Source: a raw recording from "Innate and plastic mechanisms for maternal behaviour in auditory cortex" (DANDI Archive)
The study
The authors image calcium in excitatory or inhibitory neurons of the auditory cortex of female mice during tones, recorded pup distress calls and calls morphed to be faster or slower. They ask how much cortical sensitivity to calls is innate and how experience with pups and oxytocin shape it.

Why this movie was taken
It is one of many recordings, made to follow neural responses at stages of co-housing; it was not chosen for what it shows and may be uneventful. Mouse NV115 (C57BL/6), a virgin female co-housed with a mother and litter and tested for retrieval every 12 h, was imaged in vivo 48 h before she first retrieved pups. Two-photon imaging, one grey panel: a calcium indicator (type not recorded) in excitatory neurons brightens as calcium rises with firing. The caption says tempo-morphed pup calls were played; the session name includes 61f, listed as a prototype call, so the exact stimulus is unsure. Sound times are not stored. The clip is an excerpt (raw frames 529-762 of 1220), 0 to 59.14 s, about 3.9 frames/s, with a 3-frame running mean (0.8 s) that blurs fast changes, slight smoothing and fixed contrast (gamma 0.7). No motion or bleaching correction; scale unknown; the picture may be rotated or mirrored.

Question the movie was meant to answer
Do excitatory neurons change in brightness while pup calls are played, which ones, and when?

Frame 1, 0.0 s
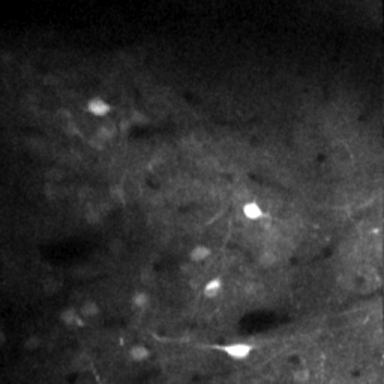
This is the auditory cortex of a living virgin mouse, two days before she first retrieves a pup. Excitatory neurons here receive sound-driven input relayed through the thalamus and from cortical neighbours, while local inhibition limits when they fire. Each spike opens voltage-gated calcium channels. The entering calcium binds the indicator and brightens the cell, then pumps and exchangers clear it, so the glow outlasts the spikes. The experiment asks which neurons pup calls drive, and whether they tolerate altered tempo, before maternal experience has fully reshaped the circuit.

In this frame, a handful of cell bodies stand out strongly, two of them with short stretches of dendrite or axon attached, while most other labelled somata are barely brighter than the surrounding neuropil, the mesh of fine processes. One bright soma is lit in only one half, perhaps because two cells overlap or the indicator is unevenly distributed within it. The dark, elongated gaps are probably blood vessels, which carry no indicator.

One moment cannot separate firing from resting brightness. The brightest neurons may be active, or may simply express more indicator, and those already at the display's ceiling could hide further rises. The dim somata have more room to reveal a response.

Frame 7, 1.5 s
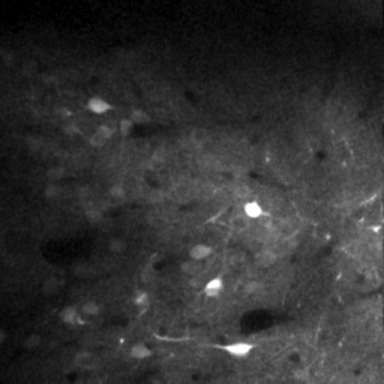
Processes of excitatory neurons on the vessel-rich side and beside the bright round neuron are probably gaining calcium, while a small movement of the cortex blurs the reading. Thin stretches of dendrite or axon and bright spots emerge there by about 0.8 s, and the diffuse neuropil around them brightens with them. Firing of cells whose somata lie at other depths would explain this.

The half-lit neuron is the best somatic candidate: after 0.8 s its signal rises by roughly a quarter and its dimmer part fills in, as calcium entry would do. A large soma on the cell-dense side, which touches a dim companion, also begins to brighten at about 1.3 s.

Movement is real in the first second, because some otherwise unremarkable somata gain up to a fifth as their outlines sharpen and a process at the lower edge vanishes. The upper neuron's dimming could therefore be clearance or a changed section. The two brightest neurons remain at the display ceiling, so their firing cannot be judged.

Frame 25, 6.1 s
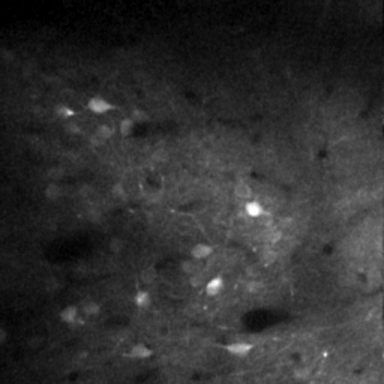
Several excitatory neurons fire at different times over these 4.6 s, while the brightest ones lose calcium. The large soma touching a dim companion rises by about 40% between 1.5 and 2.3 s without that companion. The small soma beside the bright upper neuron brightens twice, from 3.1 to 4.1 s and from 5.1 to 6.1 s, mostly at one end. Its second peak is higher, as expected if new spikes add calcium before the first load is cleared. Between these peaks, from about 4.1 to 5.1 s, the upper neuron rises by nearly half.

The spindle-shaped neuron falls by almost half as its long neighbouring process disappears, and the round and half-lit neurons decline more slowly. Clearance after earlier firing fits all three.

Processes beside the round neuron and along the vessel-rich side fade, and a kinked process emerges by 6.1 s. Most dim somata hold their brightness within a few per cent and the large vessels stay put, so these are probably changes in activity rather than drift. Without sound times, no change can be tied to a call.

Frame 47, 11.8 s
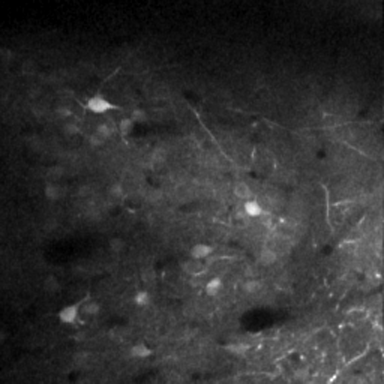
Excitatory neurons are now probably firing, and calcium is rising through their cell bodies and attached processes. The larger soma of the touching pair on the cell-dense side roughly doubles between about 8.7 and 10.5 s, with its processes lighting alongside it, and remains bright. The upper neuron brightens later, mostly between 10.8 and 11.8 s, also doubling, with several processes. Back-propagating spikes, which open calcium channels along dendrites, would explain this pairing.

In that last second, a network of fine processes also lights beyond the large vessel and across the field. Most have no visible parent soma, so they are probably dendrites or axons of cells at other depths. This could be a shared response to sound or an arousal-linked burst.

The vessels and dim neighbouring somata barely change, including the companion touching the first neuron, so a depth shift would not explain it. The spindle-shaped neuron and the small soma beside the upper neuron fade, consistent with calcium clearance. Many dim somata stay unresponsive.

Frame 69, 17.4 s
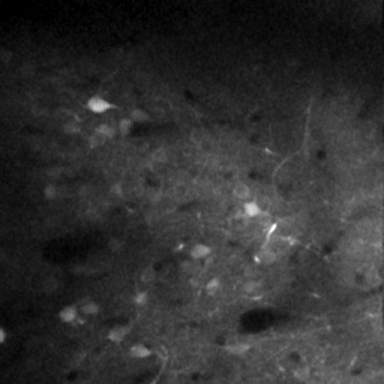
The excitatory network is firing in successive, partly separate groups rather than as one sustained response. The process network beyond the large vessel fades mostly within 1 to 2 s and is nearly gone by 14.6 s, as expected when spiking stops and calcium is pumped out. A dim soma on the cell-dense side, above the large vessel-like gap, peaks at 13.3 s at nearly twice its baseline and then declines. Fine processes around the bright round neuron peak at about 12.8 to 13.6 s, then fade too.

From 15.4 s a short, thick process below that neuron lights with a spot at its far end, and is still bright at 17.4 s. The round soma does not brighten with it, so this is probably a dendrite of a cell at another depth or a local dendritic calcium event. A neuron cut by the edge of the field rises in two steps, near 14.8 and 16.5 s. At 16.4 to 17.4 s, a long curved process lights toward the upper vessels, and a soma beside the pointed lower-edge neuron emerges.

The larger soma of the touching pair holds its calcium until about 16.4 s, then dims with its process, suggesting prolonged firing. Most quiet somata stay steady, favouring activity over drift. Whether calls trigger these groups remains unknown.

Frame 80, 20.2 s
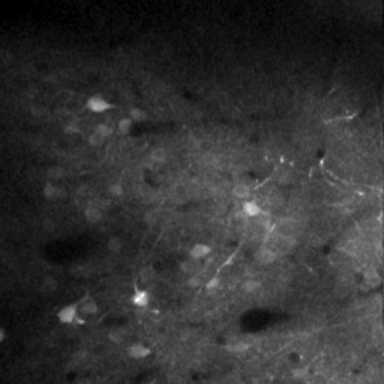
A new group of excitatory neurons is firing after a brief quiet spell, continuing the pattern of separate bursts. By 18.4 to 18.9 s the curved process toward the upper vessels and most other fine processes have faded, and the thick process below the round neuron has lost about half its rise, consistent with clearance after spiking stops.

From about 19.2 s, a dim soma between the touching pair and the half-lit neuron brightens strongly, together with a process leaving it, and reaches more than twice its baseline. The larger soma of the pair rises more modestly with its own processes. The soma-process pairing fits spikes spreading back into dendrites. Over the same second, beaded and branching processes light near the upper vessels, and a long process lights between the round and half-lit neurons. The round soma does not follow and the half-lit one gains only slightly, so the parent cell is uncertain.

The dim soma touching the pair's larger cell, and most other quiet somata, stay within several per cent, so a depth shift is unlikely to explain this burst. The near-simultaneous onset could reflect shared sound input or arousal.

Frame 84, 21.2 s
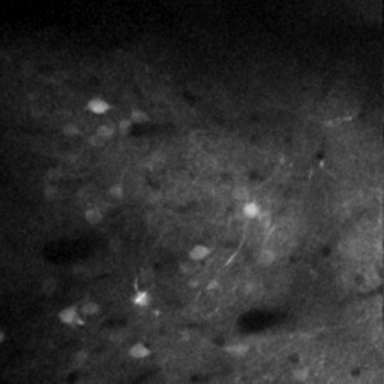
The cortex shifts slightly from about 20.9 s, so the excitatory neurons are being cut at a different level, with calcium clearance mixed in. Several quiet somata that held steady through the preceding burst now dim together by about a tenth, which separate firing events would not do. The beaded and branching processes near the upper vessels fade over about 1 s. Meanwhile, the upper neuron loses its tapered process and becomes more spindle-shaped, and a dim soma near the large vessel-like gap gains a crisper outline.

The long process below the round neuron fades at its far end but becomes slightly clearer close to that neuron. Uniform calcium decay would not do this, whereas sectioning an oblique dendrite would. Its parent could be either the round neuron or the half-lit one it reaches.

The recently brightened soma stays bright as its longer processes fade, so it remains the best candidate for recent firing. This small movement comes after the burst began and so does not account for it.

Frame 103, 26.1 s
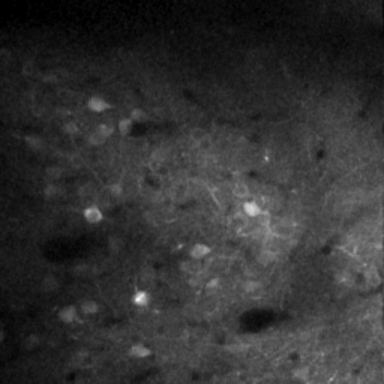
One excitatory neuron beside the large vessel-like gap on the cell-dense side has very probably just fired, and this is the most convincing response so far. Its soma, dim until about 25.1 s, more than doubles by 26.1 s and is still rising. The signal forms a ring around a darker centre, as expected when calcium rises in cytoplasm and the nucleus contains little indicator. The outline was already visible in the same place and most dim neighbours barely change, so a depth shift is unlikely to explain the rise.

It does not fire alone. The soma that brightened near 20 s climbs again by over a third from 25.1 s, and a faint soma in the lower cell-dense corner nearly doubles slightly earlier, by 25.6 s. Fine processes around the round neuron and toward the middle of the field light over the same second, so these cells may share input.

Earlier, the movement near 21 s reverses by about 22 s and the long process below the round neuron disappears by about 23 s. The upper neuron peaks at 22.0 s with its taper restored, then dims gradually, fitting calcium clearance. Without sound times, the new response cannot be assigned to a call.

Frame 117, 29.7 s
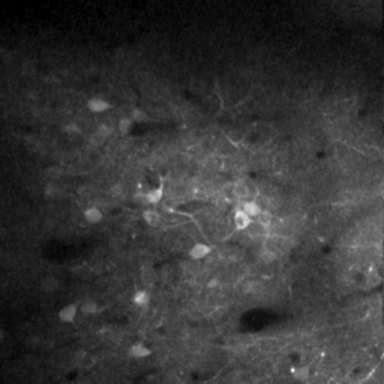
Several excitatory neurons in the middle of the field have very probably just fired nearly together, the strongest group response so far. Between 29.2 and 29.7 s, a ring-shaped soma touching the bright round neuron, a cup-shaped soma against a small dark gap, and a fainter ring-shaped soma below it all brighten, along with branching processes and scattered bright spots. Faint outlines of the first two were already in place, and many dim neighbours barely change, so although another dark gap sharpens, a depth shift is unlikely to explain it all.

The cup-shaped soma and a kinked process nearby also brightened weakly at about 27.4 s, then faded by 29.2 s. Their repeated pairing suggests shared input, or that they belong to one cell; fewer spikes the first time could explain the weaker rise.

The neuron that fired at 26.1 s dims gradually over 2 to 3 s, fitting calcium clearance, and does not rejoin. Shared sound drive or arousal could produce this burst, but call timing is unknown.

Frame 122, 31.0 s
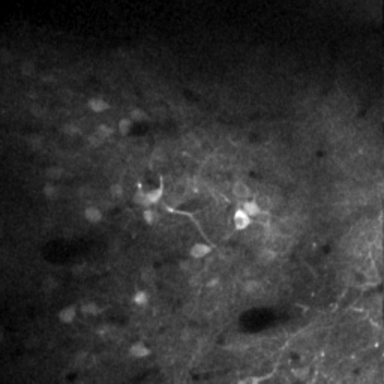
The ring-shaped neuron touching the round one probably keeps firing into this interval, so its calcium climbs further instead of decaying. Its soma brightens from 29.7 to about 30.2–30.5 s, reaching some three times its baseline, with the dark nuclear centre shrinking and short processes lighting around it. This strengthens the case for spiking that spreads back into its dendrites, while the round neuron beside it hardly changes. By 31.0 s these processes and the surrounding neuropil dim, as expected if firing is easing, while the soma stays bright. The cup-shaped soma and kinked process also hold their signal, so calcium outlasts the neuropil burst in these structures.

Between 30.5 and 31.0 s, long branching processes beyond the large vessel become bright. They look like dendrites of a cell whose soma lies outside this plane, and calcium entry is the likelier cause, because no group of quiet somata shifts in brightness as the cortex's small movements have produced before. Nearby spots and vessel edges vary with the fading neuropil glow. The delay after the central burst suggests a separate event; call timing remains unknown.

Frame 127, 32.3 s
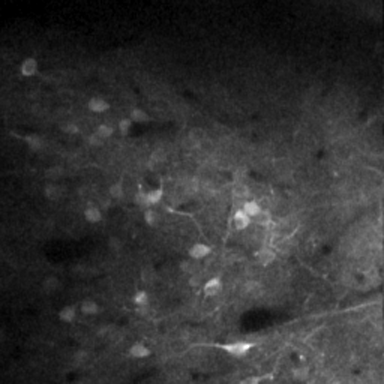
A second group of excitatory neurons has begun firing, spread across the field, while the central group winds down. The spindle-shaped, tapered neuron beside the large vessel, bright at the start but dim for the last 20 s, brightens from about 31.2 s and more than doubles by 32.3 s. A long process fills in from its soma, as expected if spikes spread into its dendrites. A ring-shaped soma at the far cell-dense margin rises from about 31 s to three times its baseline. The cap-shaped soma in the lower middle, the half-lit cell of the first frame, follows mainly after 31.7 s. Most other somata stay steady, so this is a selective change.

The ring-shaped neuron touching the round one dims throughout, consistent with calcium clearance after its firing. Fine branches nearby light up without it, so they probably belong to other cells.

Beyond the vessel, the branching processes give way to a long straight one, probably the dendrite or axon of another active cell. Quiet somata change by only about 1% across this second, so the tapered neuron's rise is firing rather than a cell newly brought into focus. Call timing remains unknown.

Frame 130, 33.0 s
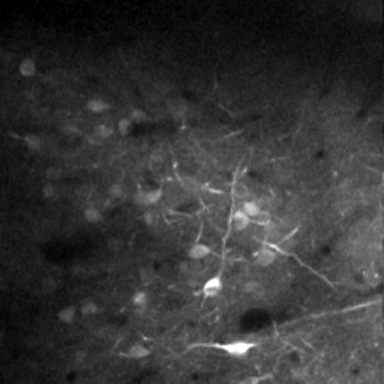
The cap-shaped neuron in the lower middle has very probably fired again or kept firing, sending calcium into its dendrites. Its soma climbs from 32.3 to 32.8 s and stays bright, while a long, thick process fills in from its upper pole past the ring-shaped neuron, with a short one at the opposite pole. This layout suggests a pyramidal cell with an apical dendrite. The dendrite was already faintly visible in place, so back-propagating spikes explain its rise better than refocusing. The tapered neuron beside the large vessel also brightens further, until part of its soma saturates the display.

The firing is broad: branches light around the kinked process and across the middle of the field, and the neuropil brightens with them. A long process lights where it meets a soma below the round neuron, which gains modestly too, so it may belong to that cell or simply cross it. The cup-shaped soma and the ring-shaped soma at the margin dim meanwhile, consistent with clearance. Quiet somata stay within a few per cent, so depth shift is not needed. Whether a call triggered the firing remains unknown.

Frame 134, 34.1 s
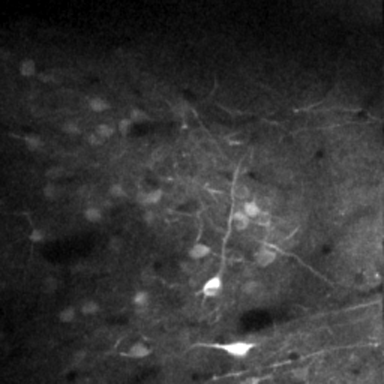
The cap-shaped neuron probably keeps firing or still holds calcium from its last burst. Its soma stays bright and its upper part fills in further, while the apical dendrite peaks near 33.5 to 33.8 s and starts to dim by 34.1 s. In other neurons, thin dendrites clear calcium faster than somata, whose cytosolic volume is larger (PMC6664352), which would explain this split. The tapered neuron stays at the display ceiling as its long process fades at the far end.

The ring-shaped neuron touching the round one keeps dimming and its dark nuclear centre reopens, consistent with clearance. The long process meeting the soma below fades too, mostly after 33.5 s, and that soma peaks and falls with it, so the two may belong together.

From 33.3 s a small soma with thin processes at opposite poles emerges beside the large vessel-like gap on the cell-dense side, and by 34.1 s it has risen about threefold. It has very probably just fired, since quiet somata stay steady. Long processes near the upper vessels and beyond the large vessel light from 33.3 to 33.8 s as shorter ones vanish, probably another set of active cells.

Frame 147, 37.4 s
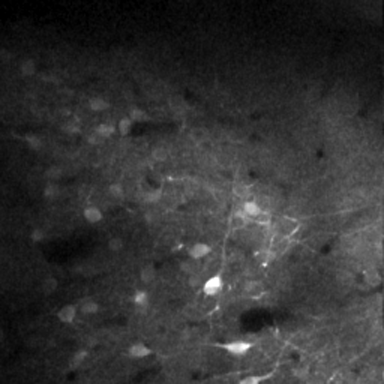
The firing group that began around 32 s is winding down, and a smaller, more local episode follows. By 35.1 s the long processes beyond the large vessel, near the upper vessels and by the soma below the round neuron have mostly faded. The tapered neuron then dims and its process shortens, consistent with calcium clearance. The small bipolar soma loses its processes within a second but its own signal decays over several, as calcium does after a burst.

The cap-shaped neuron fires again: its apical dendrite, which had fallen by 35.3 s, brightens to a second peak at about 36.4 s, just as its soma rises slightly near the display ceiling. Only after 36.9 s does the dendrite dim clearly.

From 35.8 s bright spots persist below the round neuron, and branching processes join them by 37.4 s without that neuron brightening, so they are probably another cell's dendrites or axons; the soma beneath them gains modestly at the same time. The neuron by the cell-dense vessel-like gap that fired near 26 s brightens again from about 36 s, with a thin process, and a neuron at the lower edge gains a curved process. Quiet somata stay nearly steady, so these are probably calcium signals.

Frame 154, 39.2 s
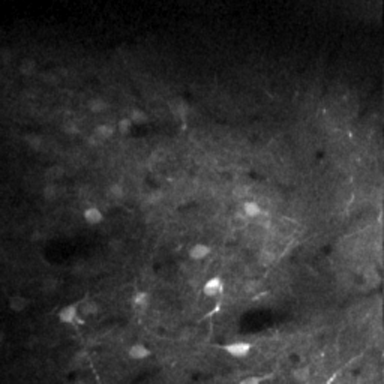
The larger soma of the touching pair, the one that was bright at 10 to 16 s and at 20 s, has very probably fired again. It roughly doubles from about 37.4 to 38.4 s, while several dendrites fill in from its poles and a beaded process emerges farther out by about 38.4 s. Spikes spreading into the dendrites would explain this pairing, especially as the dim soma touching it does not follow. The beaded process could be its axon, but its connection is unclear. A very faint soma nearer the field edge triples at almost the same moment, to a peak at 38.9 s, so the two may share input.

The cap-shaped neuron's apical dendrite fades to near nothing by 39.2 s. A process below its opposite pole brightens from 37.1 s and can be traced past the soma's flank. As one rises while the other falls, this process probably belongs to a neighbouring active cell, or to a branch driven separately.

The branches below the round neuron hold until about 38.4 s, then fade, consistent with an ending episode. Scattered spots lighting near the upper vessels from 38.4 s have no visible soma. Call timing remains unknown.

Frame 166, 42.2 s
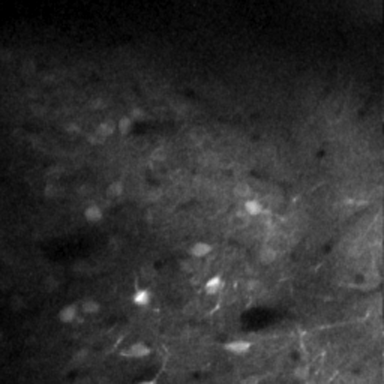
A neuron between the touching pair and the cap-shaped neuron, the one that brightened near 20 s, has very probably just fired strongly. Its soma, dim and patchy until 39.4 s, brightens sharply by 40.2 s and partly reaches the display ceiling by 40.7 s, as short processes light around it and a long, thin one extends away. The long process is mostly gone by 41.2 s while the soma stays bright, fitting faster dendritic clearance.

The cortex makes a brief movement at 39.4 to 40.2 s: some quiet somata dim by up to a quarter while the lower-edge soma and the tapered neuron brighten, and most of this reverses by about 41 s. The tapered neuron's short rise is therefore probably not firing. The new neuron's response is, because it stays high after the others recover.

The neuron that fired at about 38 s loses its dendrites and then dims, and the tapered neuron also falls overall, so both are probably clearing calcium. From 41.2 s, branching processes appear beyond the large vessel and a lower neuron gains a tapered process, after the movement has ended, so these are probably active processes. Call timing remains unknown.

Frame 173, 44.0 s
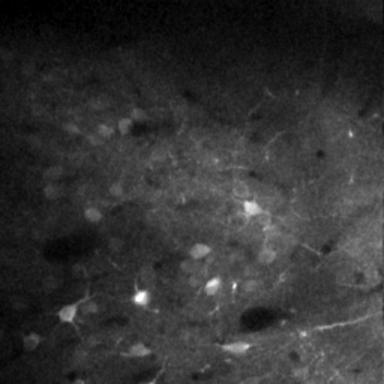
Several excitatory neurons fire nearly together, mostly between 43.0 and 44.0 s, in a burst with a wide but modest neuropil rise. The larger soma of the touching pair nearly doubles again as dendrites fill in at several poles, while its dim companion does not follow. This repeats its 38 s behaviour, in the same place and with the same dendrites, so the earlier event was very probably firing too. A previously faint ring-shaped soma in the lower cell-dense corner triples over the same interval, and the round neuron begins to brighten at 44.0 s. Fine processes light near the upper vessels in the same step.

The image shifts sideways by a very small amount near 42.5 s, but quiet somata keep their brightness within several per cent through the burst, so a depth change would not explain it. Shared sound drive or arousal could, though call timing is unknown.

Beyond the large vessel, a long process brightens earlier, by 42.8–43.0 s, and stays bright as its side branch fades, which fits activity in a separate cell. The neuron that fired at about 40 s stays near the display ceiling, so clearance cannot be followed there.

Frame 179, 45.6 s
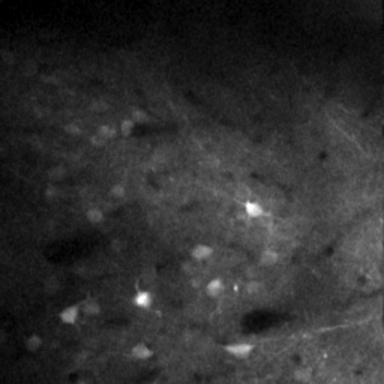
The round neuron joins the burst that began a second earlier, and the cells that led it start to clear calcium. Its soma rises by about a fifth more to 44.5 s, enough to touch the display ceiling, as short dendrites become clear, including one extending toward the upper vessels. These dendrites fade by 45.6 s while the soma stays bright, fitting spikes that spread outward followed by faster dendritic clearance.

The corner soma peaks at 44.5 s and falls by about a third. The larger soma of the touching pair loses its dendrites, mostly after 45.1 s, while its soma declines only slightly, the same soma-dendrite split. Ring-shaped somata around the round neuron blur into the neuropil and fine processes near the upper vessels fade while a straight one emerges beyond them.

The cap-shaped soma has dimmed by about a quarter, mostly by 44.3 s, so its calcium is probably clearing too. A small sideways displacement by 45.6 s moves neurons and vessels together, but the quiet somata mostly keep their brightness within a tenth, so it changes position more than depth. Call timing remains unknown.

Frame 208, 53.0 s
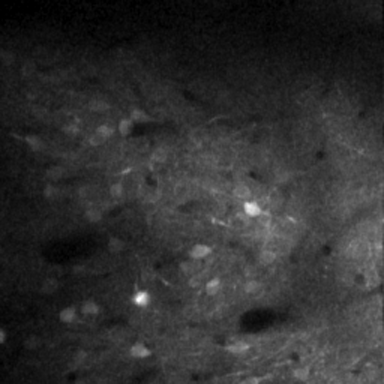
The group that fired near 44 s is clearing calcium, while a few excitatory neurons fire again on their own schedules. The larger soma of the touching pair falls gradually until, by about 50 s, it is little brighter than its dim companion, and the tapered and cap-shaped neurons also decline. The cell at the lower edge below the pair changes little, so the loss is selective.

The neuron that fired at about 40 s shows longer, branching dendrites at 46.9 s as its soma reaches its highest level, near 47.1 s, so it has probably fired again. The round neuron rises a second time, by about a fifth, from 47.6 to 49.2 s. A neuron cut by the edge of the field climbs more than threefold from 50.4 to 52.0 s, and the pair's larger soma makes a small rise at about the same time.

Fine processes beyond the large vessel and along the lower edge brighten around 48 to 50 s, then largely fade without a visible parent soma. A brief movement at about 49.4 to 50 s, when some quiet somata dim by up to a fifth and then recover, complicates that moment only. No change can be tied to a call.

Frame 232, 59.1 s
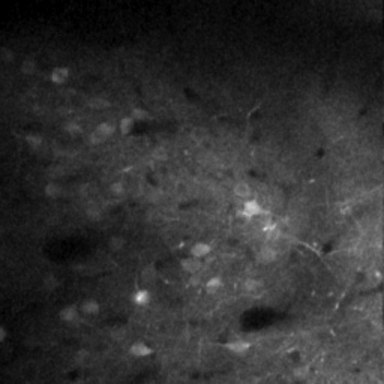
Three excitatory neurons very probably fire one after another here, giving the clearest calcium transients of the clip. A soma in the central cluster, dim at 53.0 s, more than doubles by 54.0 s, then loses about three quarters of that rise by 57 to 58 s while the soma touching it holds steady. The spindle-shaped neuron beside the vessel just below the cluster doubles by 55.0 to 55.3 s with its tapering process, and loses most of that rise by 57.6 to 58.4 s. A ring-shaped soma far out on the cell-dense side starts at about 54.5 s, peaks more than fourfold at 56.1 to 56.3 s and is still decaying at the end. Its neighbour farther out makes a smaller rise at 53.5 s.

Each fast rise and slower fall fits spike-driven calcium entry followed by clearance, and stable neighbours and vessels make a depth shift unlikely. The one-second steps suggest separate drives, or neurons with different response delays, rather than a shared burst.

From 56.6 s a short, thick process and a spot below the round neuron light in the same place and shape as at 16 to 17 s, so one dendrite has probably been active twice; again the round soma does not rise with it. Other branches light toward the brighter neuropil. These neurons are good response candidates, but without sound times none can be called call-driven.

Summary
Excitatory auditory cortical neurons integrate thalamic and cortical input under local inhibition. Spikes admit calcium, which brightens the indicator until pumps and exchangers clear it.

Over 59 s, activity was selective and staggered. Small sets of neurons, with their dendrites and the neuropil around them, brightened within about a second and faded over several. Clear episodes came near 9–12 s, 16–17 s, 19–20 s, 25–27 s (three somata), 29–30 s (a central group), 31–34 s (spindle, far ring, cap-shaped and bipolar cells), 36–40 s, 43–44 s (three somata almost together) and 53–56 s (three in succession). The spindle, round and half-lit cells, brightest at 0 s, lost calcium over the first 10 to 20 s, probably after earlier firing.

The same cells recur: the tapered cell is the spindle cell of 0 s, the cap-shaped cell is the half-lit one, and the 40 s neuron is one that brightened at 20 s. The tissue moved briefly in the first second and near 21–21.7, 39.4–40.2 and 49.4–50 s, when some quiet somata dimmed together and then recovered. Between these moments most quiet somata held their brightness within several per cent apart from small rises with the neuropil, so depth drift does not explain the activity.

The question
The movie answers this partly. Some excitatory neurons do change brightness, very probably through calcium entry, by about 1.4 to 5 times. The strongest are the soma by the cell-dense vessel gap (25–27 s), the central ring- and cup-shaped somata (29–30 s), the spindle and cap-shaped cells with their dendrites (31–34 s), the small bipolar soma (34 s), the larger soma of the touching pair (2, 10, 20, 38 and 44 s), the 40 s neuron and three cells at 54, 55 and 56 s. Cells at the display ceiling could hide responses. Most somata show no clear response.

It does not show whether calls caused any of this. Sound times are missing, the stimulus is uncertain, and spontaneous or arousal-linked firing remains possible. Call preference and tempo tolerance cannot be judged.

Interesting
1. Individual neurons and dendrites have recurrent, partly separate active periods. The larger soma of the pair fires about five times, the spindle cell at 33 and 55 s, a kinked process at 6, 27 and 30 s, and one thick dendrite at 17 and 57 s, each time in the same place. This could reflect different inputs or tuning. Confidence is high for the recurrence, low for the cause. Repeats with sound times and pupil tracking would test it.

2. Calcium in dendrites and somata follows different courses. The cap-shaped cell's apical dendrite rises with the soma at 33 s and again at 36 s, then fades by 39.2 s while the soma is still bright. Faster dendritic clearance, known from other cortical neurons (PMC6664352), would explain it; tilt could contribute. Confidence is moderate. Fast multiplane imaging of single cells would test it.

3. Neuropil brightness rises and falls about every 3.5 s, and soma onsets lean weakly toward the same rhythm. In visual cortex, neuropil responds to stimuli more reliably than single cells do (PMC5519560), so paced sound is one explanation; a brain-state rhythm is another. Two other recordings of this mouse lack a clear version of it. Confidence is low. Sound times would settle it.

4. Some somata are rings while others, including the round neuron, look filled. With virally expressed indicators, filled nuclei can mark cell stress (PMC4177405), but a section missing the nucleus looks similar, and the round neuron still shows rises at 44 and 49 s. Confidence is low. Depth stacks with a nuclear marker would test it.

